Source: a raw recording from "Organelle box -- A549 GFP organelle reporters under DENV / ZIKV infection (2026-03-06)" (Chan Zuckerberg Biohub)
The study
Live A549 human lung adenocarcinoma cells, each well carrying one GFP-tagged organelle marker (MAP4, TOMM70, VPS35, ATG101, ATP1B3 or PEX3), were imaged in 3D every 6 h on a spinning-disk confocal, in two uninfected wells, one dengue-infected well and one Zika-infected well per marker.

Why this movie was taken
It is one of 8 Zika fields (well D4) with the ATG101 marker, part of a systematic collection for comparing organelles with and without infection; it was not chosen for any event. Left panel: GFP-tagged ATG101 (marker for autophagosome formation sites), maximum projection that may not span the whole cell depth, gamma 0.7, fixed contrast; the brightest parts can saturate. Right panel: label-free phase of the same field, one plane, reconstructed from brightfield. 0.353 µm per pixel. Only 4 frames, at 0, 6, 12 and 18 h after the first; filming began a few hours after virus was added (exact time and dose not given). No channel shows which cells are infected. Cells can move, divide or detach unseen between frames. Bleaching, drift and focus are uncorrected. Fields of one well may overlap and are not independent replicates.

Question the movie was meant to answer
Do the distribution and brightness of GFP-ATG101, and the number and shape of the cells, change over 18 h in a Zika-exposed well, and if so how, compared with uninfected and dengue wells?

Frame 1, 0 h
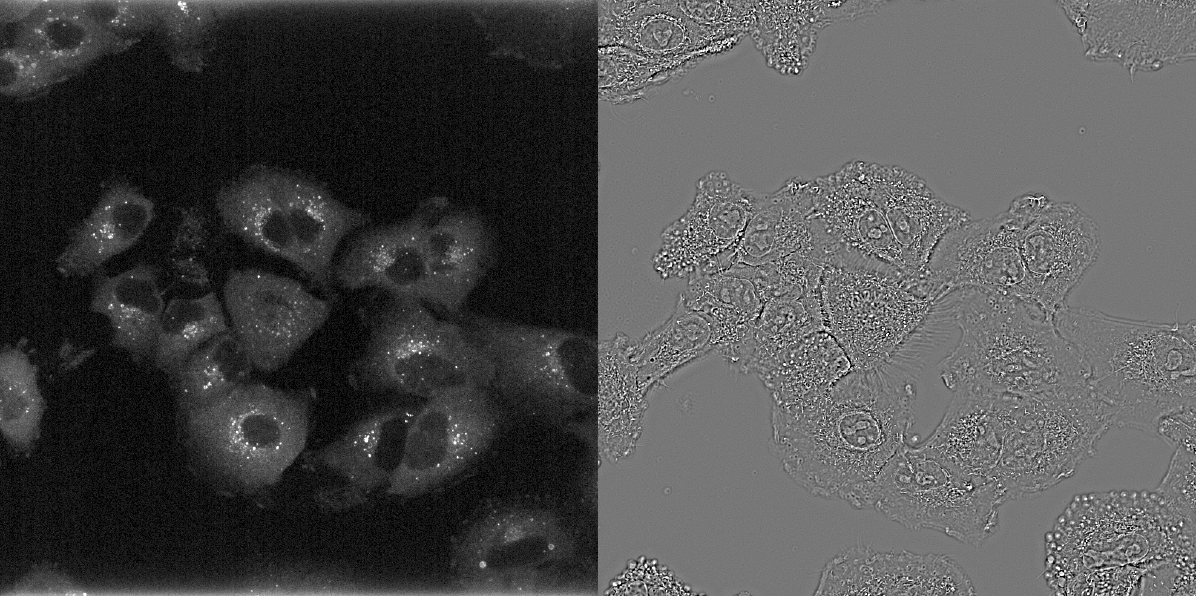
These A549 lung carcinoma cells carry GFP on ATG101, a subunit of the ULK1 complex (ULK1, ATG13, FIP200, ATG101) that starts autophagy. ATG101 pairs with and stabilises ATG13. In other cells, well-fed mTORC1 restrains the complex and leaves it mostly cytosolic; starvation or stress gathers it into short-lived puncta on the ER, where phagophores form. Zika also remodels ER, into replication sites, and in other cell types has been reported both to induce autophagy and to block ER-phagy, so the marker could shift either way.

At this first time point, a few hours after virus was added, the cells look healthy: they are spread in a cohesive island with thin lamellae and intact nuclei, without obvious rounding or blebbing. ATG101 fills the cytoplasm and is largely excluded from nuclei, with bright puncta clustered beside the nucleus in most cells; one central cell has finer, scattered puncta. Some cells evident in phase are nearly dark in GFP, so expression differs between cells. The puncta may be initiation sites, but their juxtanuclear clustering also fits tagged protein or autofluorescent material in late endosomes and lysosomes, and a snapshot cannot show autophagic flux. Nothing here identifies infected cells, so this serves as an early reference, not an uninfected baseline.

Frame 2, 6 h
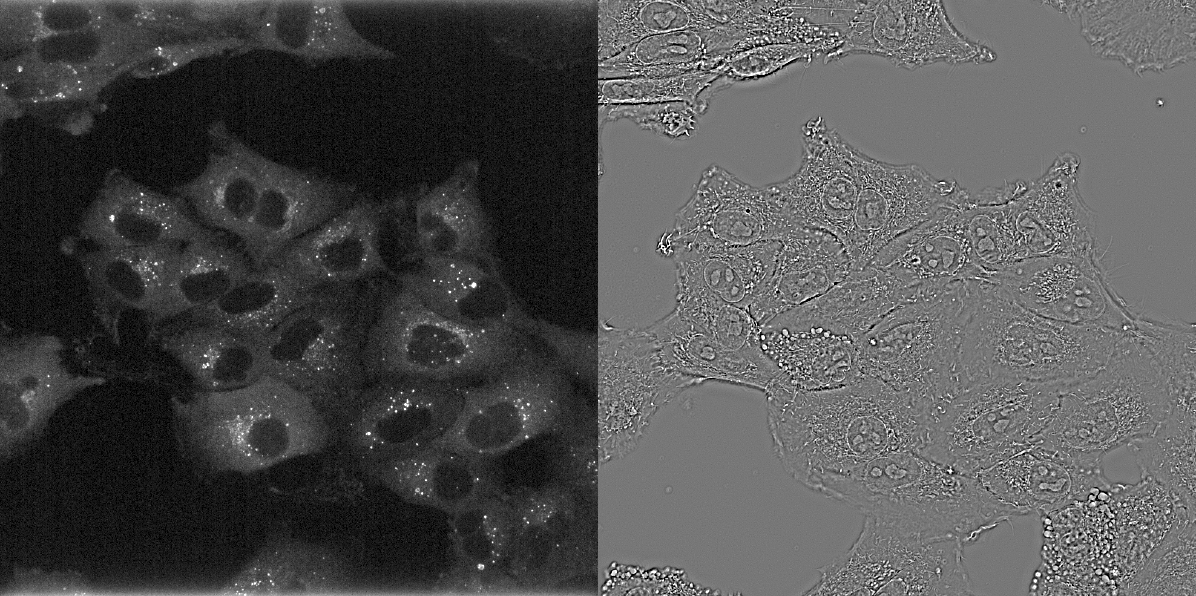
The cells kept growing and moving over these 6 h: the island is more tightly packed, with more nuclei in view and broad, thin lamellae meeting where gaps had been, and cells along the upper edge have spread. Division and immigration could both contribute. The central cell that had fine, scattered puncta and only a faint nuclear outline at 0 h may have been entering mitosis, when organelles disperse. Its place now holds interphase cells with clear nuclei and puncta beside them, possibly including its daughters, though no division was caught.

ATG101 shows no shared shift. Cytosolic signal and juxtanuclear puncta persist in most cells, although the cell with two adjacent nuclei has fewer bright puncta. This argues against widespread, strong recruitment or loss so far, but not against changed flux. A few cells are packed with large round vesicles in phase, more conspicuous than before; lipid droplets or vacuoles are possible, and Zika cannot be assigned as the cause.

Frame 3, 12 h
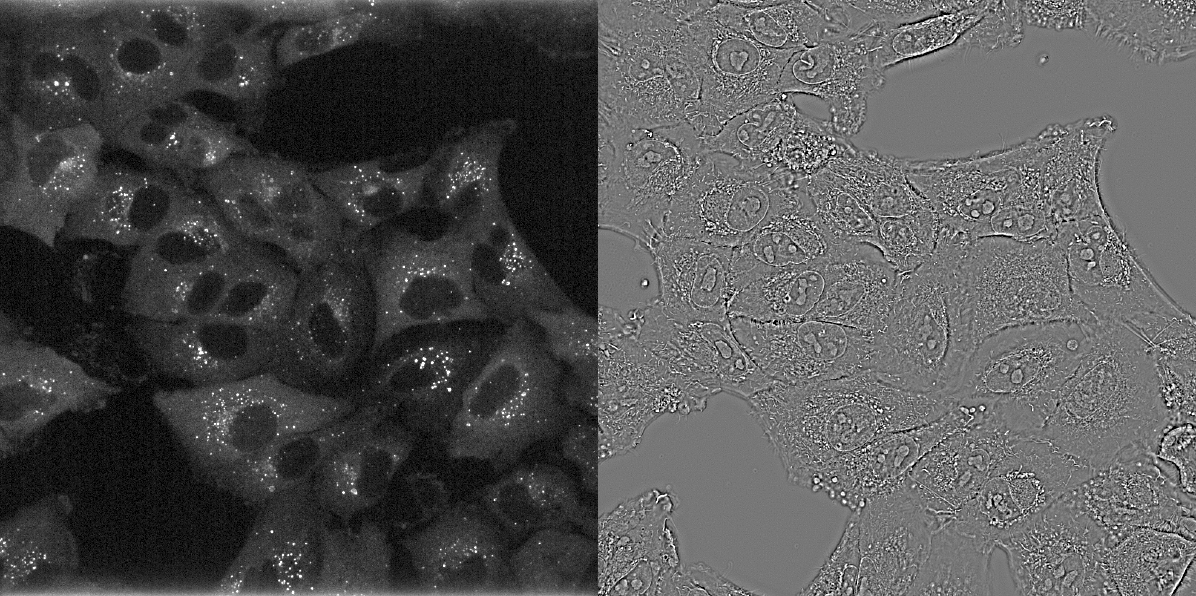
The cells are still spreading, migrating and probably dividing. The upper group has advanced and joined the central island, closing most of the gap between them, and more nuclei lie in view. There is no widespread rounding or detachment, so no obvious cytopathic effect has appeared. The large-vesicle cells are far less conspicuous; their vesicles may have shrunk, or the cells may have moved or been lost.

ATG101 remains mostly cytosolic at much the same level, but its bright puncta have multiplied: per area of GFP-positive cell they are about 1.7 times as dense as at 6 h. Beside some nuclei they form dense groups, and the large cell at the island's lower edge holds about 40, up from about 25, reaching farther through its cytoplasm. More initiation sites, or slower clearance of tagged protein from late endosomes and lysosomes, could explain this. GFP-poor cells, visible in phase beside the left gap, lack comparable bright puncta, which weakens the autofluorescence explanation. Three uninfected fields and a dengue field grow crowded over the same hours with little change in puncta density, so crowding alone or a plate-wide focus shift is a poor explanation. A second field of this Zika well also barely changes, so the rise cannot be assigned to the virus.

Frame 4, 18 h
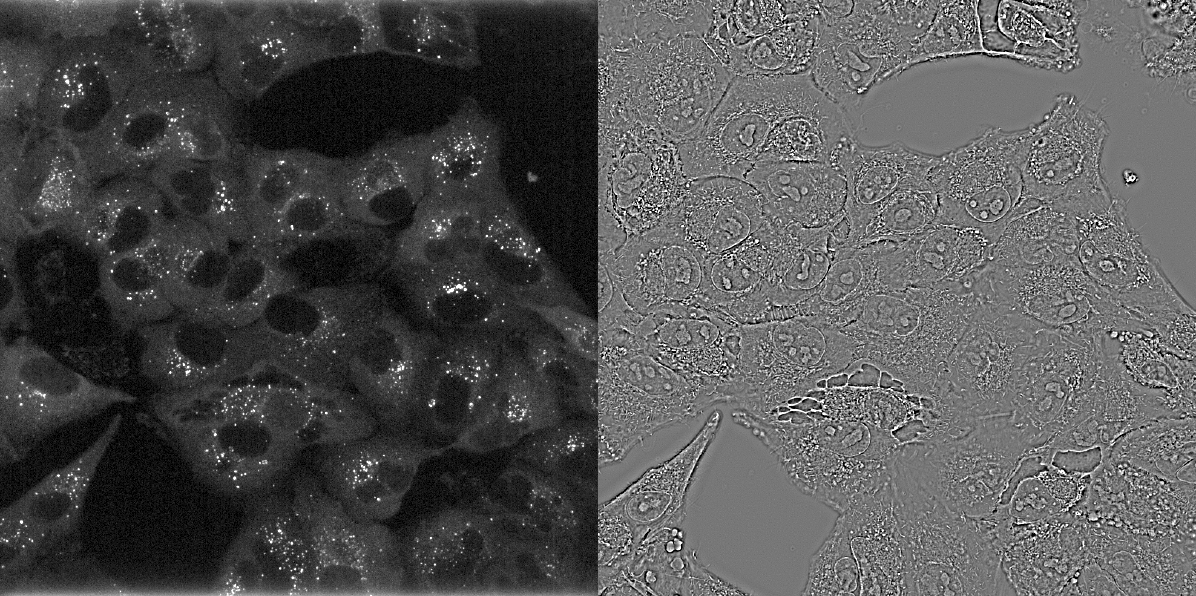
A few cells now have large clear compartments in or beside them, while the sheet as a whole still grows and migrates: upper cells have advanced around the upper gap, more nuclei are in view, and a tapered cell reaches from below toward the island's left side. In the large cell at the island's lower edge, polygonal compartments about 4 to 10 µm wide arc around the granular, puncta-rich zone beside its fainter nucleus, which has the nuclear ATG101 level this cell showed before; the darker nucleus below probably belongs to its neighbour. ATG101 drops sharply inside the compartments, in the largest almost to the cell-free level, but cytoplasm lies on both sides of them. They are therefore more probably swollen vacuoles than gaps between cells, although a cell shrinking away from neighbours and leaving strands behind is not excluded. A cell at the upper free edge has similar spaces enclosed by a thin rim. Spaces beside a GFP-poor cell at lower right are as dark as cell-free areas and could be gaps. Another field of this Zika well has a comparable honeycomb at 18 h, and none was found in three uninfected fields or one dengue field. Zika swells ER into vacuoles in other cells (PMC6971992), so a viral cause is plausible, but few cells are affected and none is known to be infected.

ATG101 stays cytosolic with juxtanuclear puncta, some in coarse, bright clusters capping nuclei, and bright puncta are denser again by about 30%. Cells still differ widely, and one central cell is almost dark. Coarser clusters could mean slower clearance, or simply gathering of existing structures. No field-wide death is evident.

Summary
ATG101 stabilises ATG13 in the ULK1 complex, which starts autophagy. In other cells the complex stays mostly cytosolic when nutrients suffice and gathers briefly at ER sites under stress. Zika also remodels ER, so infection could plausibly alter this pool.

At 0 h the A549 cells form a spread island with cytosolic ATG101, largely excluded from nuclei, and puncta beside most nuclei. By 6 h more nuclei are in view and lamellae fill gaps, with no rise in puncta density. One central cell with fine, scattered puncta at 0 h has been replaced by interphase cells, perhaps its daughters. By 12 h the upper group has joined the island and bright puncta are clearly denser. By 18 h the sheet is denser and some puncta form coarse juxtanuclear clusters. Clear polygonal compartments, probably vacuoles, have appeared in the large lower cell, with similar spaces in or beside a few others. Through 18 h the cells keep spreading, migrating and probably dividing, without widespread rounding or loss.

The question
This movie, set beside a few others, answers the question partly. Nuclei in view roughly double, from about 20 to about 40, through division, immigration or both, and cells pack more closely while mostly staying flat. ATG101 keeps its cytosolic-plus-puncta pattern and its typical cytosolic level hardly changes. Bright puncta per area of GFP-positive cell double from 0 to 18 h, all of the rise coming after 6 h. They rise about 1.2 to 1.3-fold in three uninfected fields and one dengue field, and 1.4-fold in a second field of this Zika well. The strong rise is therefore not shared across the well, and the smaller difference in its sister field is too slight, with one well and unidentified infected cells, to show a Zika effect. Focus, bleaching and cell turnover remain uncorrected. Honeycombs of clear compartments were found at 18 h in both Zika fields examined and in none of the uninfected or dengue fields, which fits a viral effect in a few cells but does not prove one.

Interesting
1. Clear polygonal compartments ring the organelle-rich zone of the large lower cell at 18 h. ATG101-bearing cytoplasm lies on both sides, so swollen vacuoles, which Zika forms from ER in other cells (PMC6971992), are more likely than intercellular gaps. Confidence is high that they are present, moderate that they are vacuoles, low that they are viral. ER-membrane and fluid-phase dyes with faster 3D imaging, plus viral staining, would separate these.

2. Bright ATG101 puncta multiply after 6 h and form coarse clusters capping some nuclei, most clearly at 18 h. They could be tagged protein in late endosomes or lysosomes, aggregates, or grouped initiation sites. Confidence is high that they increase here, low about what they are. FIP200, WIPI2, p62 and LAMP1 co-staining, with bafilomycin to test clearance, would help.

3. Cells packed with large round vesicles stand out at the lower right at 0 and especially 6 h, but far less at 12 h. Such cells also occur in the uninfected wells, so they need no virus. Lipid droplets consumed by lipophagy or lipolysis are one possibility for their loss; departure of those cells is another. Confidence in turnover is low. Tracking every few minutes with a neutral-lipid dye, with and without lipase or autophagy inhibitors, would test it.

